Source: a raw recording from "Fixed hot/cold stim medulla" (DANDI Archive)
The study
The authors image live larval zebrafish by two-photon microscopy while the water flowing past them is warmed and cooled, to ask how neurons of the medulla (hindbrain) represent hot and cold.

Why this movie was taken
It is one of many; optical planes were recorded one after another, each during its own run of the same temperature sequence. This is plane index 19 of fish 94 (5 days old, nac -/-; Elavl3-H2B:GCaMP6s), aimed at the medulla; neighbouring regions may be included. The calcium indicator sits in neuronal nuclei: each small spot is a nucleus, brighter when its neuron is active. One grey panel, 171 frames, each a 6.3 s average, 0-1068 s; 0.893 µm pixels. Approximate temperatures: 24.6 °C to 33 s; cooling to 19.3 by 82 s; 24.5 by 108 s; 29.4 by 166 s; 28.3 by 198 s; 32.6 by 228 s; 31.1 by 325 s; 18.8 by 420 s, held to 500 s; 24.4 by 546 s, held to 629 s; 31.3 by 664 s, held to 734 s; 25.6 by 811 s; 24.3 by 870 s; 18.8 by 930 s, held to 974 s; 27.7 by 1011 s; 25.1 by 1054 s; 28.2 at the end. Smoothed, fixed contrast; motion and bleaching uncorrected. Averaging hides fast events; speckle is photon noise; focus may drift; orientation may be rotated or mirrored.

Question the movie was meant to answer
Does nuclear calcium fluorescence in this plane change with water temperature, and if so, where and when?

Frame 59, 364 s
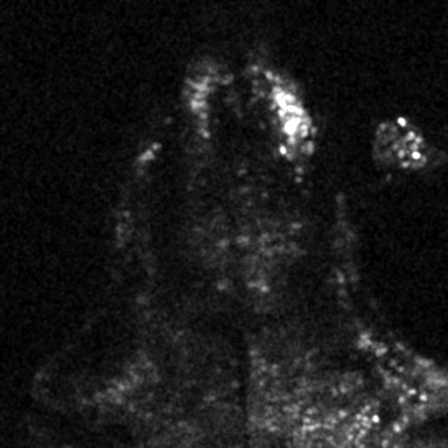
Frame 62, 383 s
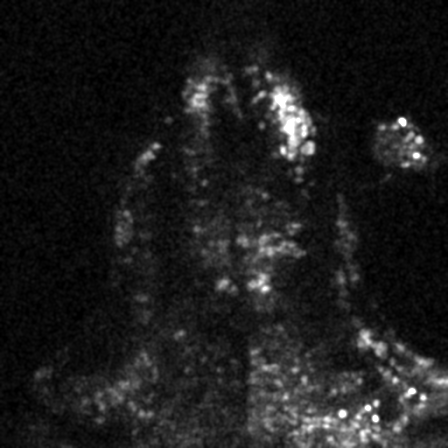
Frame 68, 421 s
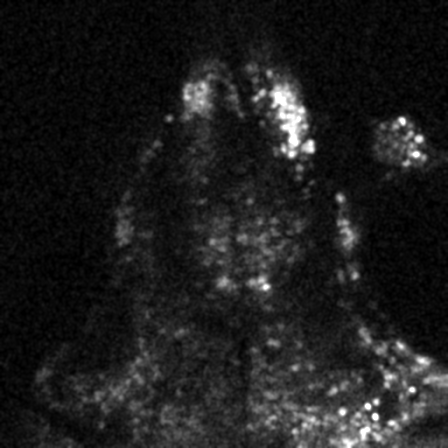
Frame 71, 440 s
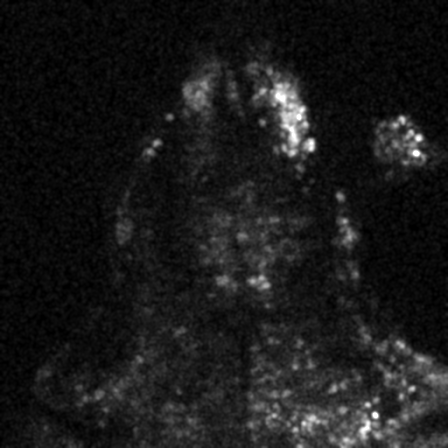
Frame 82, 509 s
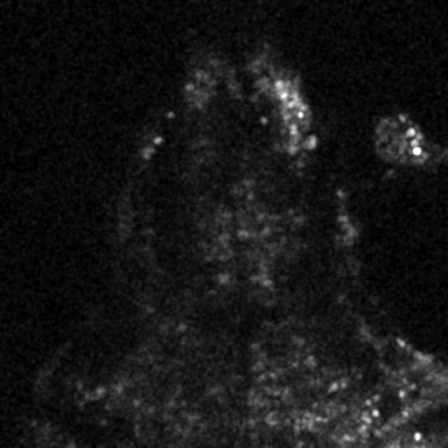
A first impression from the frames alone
At the same temperature, the midline pair is on after heat and off after cold. Seen: the pair is distinct at about 24-25 °C when the water arrives from heat (383, 842-886 s). It is indistinct at about 24.4 °C after cold (553-635 s), and it stays quiet while the water cools gently from 27.7 to 25.1 °C soon after deep cold (1011-1055 s). It fades only slowly through both 19 °C holds. Neither absolute temperature nor cooling rate alone predicts this. Inference: the neurons may report cold relative to a running average of recent temperature, with a time constant of a minute or more. A hysteretic change of depth in the mount is the main rival.

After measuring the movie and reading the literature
Cold-driven neurons respond according to recent temperature history
In one zebrafish larva, two cold-activated cell groups glow at about 24.6 °C after warm water but not after cold water; tissue movement could explain this pair, yet 546 of 1,134 cold-activated spots in six recordings lean the same way (181 the opposite way), and in two recordings the lean survives when tissue position is matched.

What could not be tested comes first. This movie cannot show that the pair's on/off difference is neural: at 24-25 °C no frames after heat and after cold share the same tissue position, depth was not measured, and once displacement is allowed as a nuisance a history term barely improves the pair's fit (BIC -1086 to -1093). Untuned spots in this plane are also biased after heat (56 up, 35 down of 128).

What is seen is clear. Two clusters of cold-activated nuclei beside the midline are on near 24.6 °C when the water comes from heat (L 0.142, R 0.210) and absent when it comes from cold (0.004, 0.001), with frame noise 0.003. They stay silent while the water cools from 27.0 to 25.4 °C soon after deep cold, and fade during both cold holds. A weak residual after the first short cold is a small exception. The display range did not create this, but uncorrected movement could: displacement correlates 0.94 with temperature minus a 30 s average.

The other movies show that history dependence is not only movement. With cold spots chosen only in the late holds, 546 of 1,134 are higher after heat, 181 are higher after cold and 407 are unclear, with the same sign in six of six movies and three fish. The bias exceeds that of untuned spots in five of six movies by a spatial-block interval; plane 16 fails. In the two movies where tissue position and temperature could be matched, the bias persists: fish 73, cold 94/13 of 183, untuned 25/29, warm 8/75; plane 1 of fish 94, cold 74/29 of 160, untuned 29/34, warm 23/45. Out-of-focus movement should not sort spots by tuning. Warm spots mirror the cold ones in five of six movies, not in plane 2.

I therefore accept adapting cold-tuned activity for the counted populations (0.75), and give it even odds as the main cause for this pair, with movement at 0.4. The stronger idea, a running average over a minute or more, is not established. Fitted time constants run from seconds to unbounded, leaky models often fail on held-out halves, and temperature plus rate generalises best for the pair. Fatigue after deep cold cannot be separated from comparison with a mean.

The source paper was not found. The nearest opened paper, PMC10310322, already describes slow heating and cooling filters in larval zebrafish neurons. Same-temperature history dependence in planes aimed at the medulla is the modest remainder, and needs volumetric imaging with a calcium-insensitive nuclear marker.

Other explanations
1. Thermal movement of the mount: 0.4 as main cause for this pair, 0.1 for the populations. FOR: displacement -4.8 to +6.7 px correlates 0.94 with temperature minus a 30 s average; temperature x displacement beats leaky models for the pair (BIC -1093 vs -1034) and for the main population (-751 vs -735); low-activity texture groups by history (r 0.48 near the pair); untuned spots in this movie are biased too; the midline outline changes even in fish 73, so depth may move there as well. AGAINST: the pair is on at +1.0 px (cold hold) and +0.2 px (start), off at +0.8 px (1040-1056 s) and +1.5 px (600-628 s), though temperatures differ between some of these; displacement models lose in the other 5 movies; matched-displacement counts above.
2. Absolute temperature plus instantaneous cooling rate: overlaps with adaptation, 0.2. FOR: for the pair it generalises best (held-out R2 0.81/0.79 without displacement, 0.92/0.86 with), and leaky models fail one held-out half (-0.55, -0.45). AGAINST: without displacement it predicts 0.06 at 1040-1056 s (seen 0.00) and 0.08 at 835-870 s (seen about 0.17).
3. Fatigue or after-suppression following deep cold: not separable; the weak residual after the short first cold fits it.
4. Absolute temperature alone (R2 0.51) or rate alone (0.26): rejected for the pair.
5. Bleaching or trend: unlikely, as off windows bracket the on window.
6. Averaging, smoothing, display: 6.3 s averages and 1.3 px smoothing cannot make a minutes-long on/off difference; clipping checked. Lack of 3D motion correction can (rival 1).

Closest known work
Nearest: PMC10310322 (MINE, eLife 2023; passages opened). Same: larval zebrafish, brain-wide calcium imaging; clusters respond to heating or cooling over slow timescales through temporal filters with a zero crossing, which amounts to comparison with recent temperature; a hindbrain cluster computes heating rate. Differs: the slow cluster pair is enriched in forebrain; passages read show no same-temperature hysteresis and no long cold holds. What is left as new: same-temperature history dependence, with opposite sign in warm-tuned spots in 5 of 6 movies, in planes aimed at the medulla.
PMC12151342 (PLoS Comput Biol 2025; passages opened): swim initiation depends on temperature derivative; behaviour only.
PMC10624821 (Drosophila, 2023; passages opened): second-order thermosensory cells range from non-adapting to fast-adapting.
PMC13171105 (mouse cold-selective lamina I, 2026; passages opened): notes Trpm8 afferents likely adapt at steady 25 °C.
PMC4843090 (insect review; opening only, not read): receptors excited by cooling, inhibited by warming.

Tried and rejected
First registration failed, replaced. First population test chose cold spots during cooling, which favours cells visible in the from-heat position; redone with hold-based selection, which weakened the bias. Results against a general rule: 181 of 1,134 cold spots go the other way and 407 are unclear; plane 16 cold-minus-untuned interval includes zero ([-0.02,0.36]); main-movie untuned spots are biased; plane 2 warm spots do not mirror (37/52); the start-of-run 'on' state fails in fish 90 (22/173) and plane 1 (40/66), and is balanced in plane 2 (57/53). Population leaky models often fail when held out, so their BIC advantage is only in-sample. Texture correlation could not separate depth from activity. The comparison with 1038-1054 s is partly confounded (about 26 °C). Spots are local maxima of variance, not curated cells.

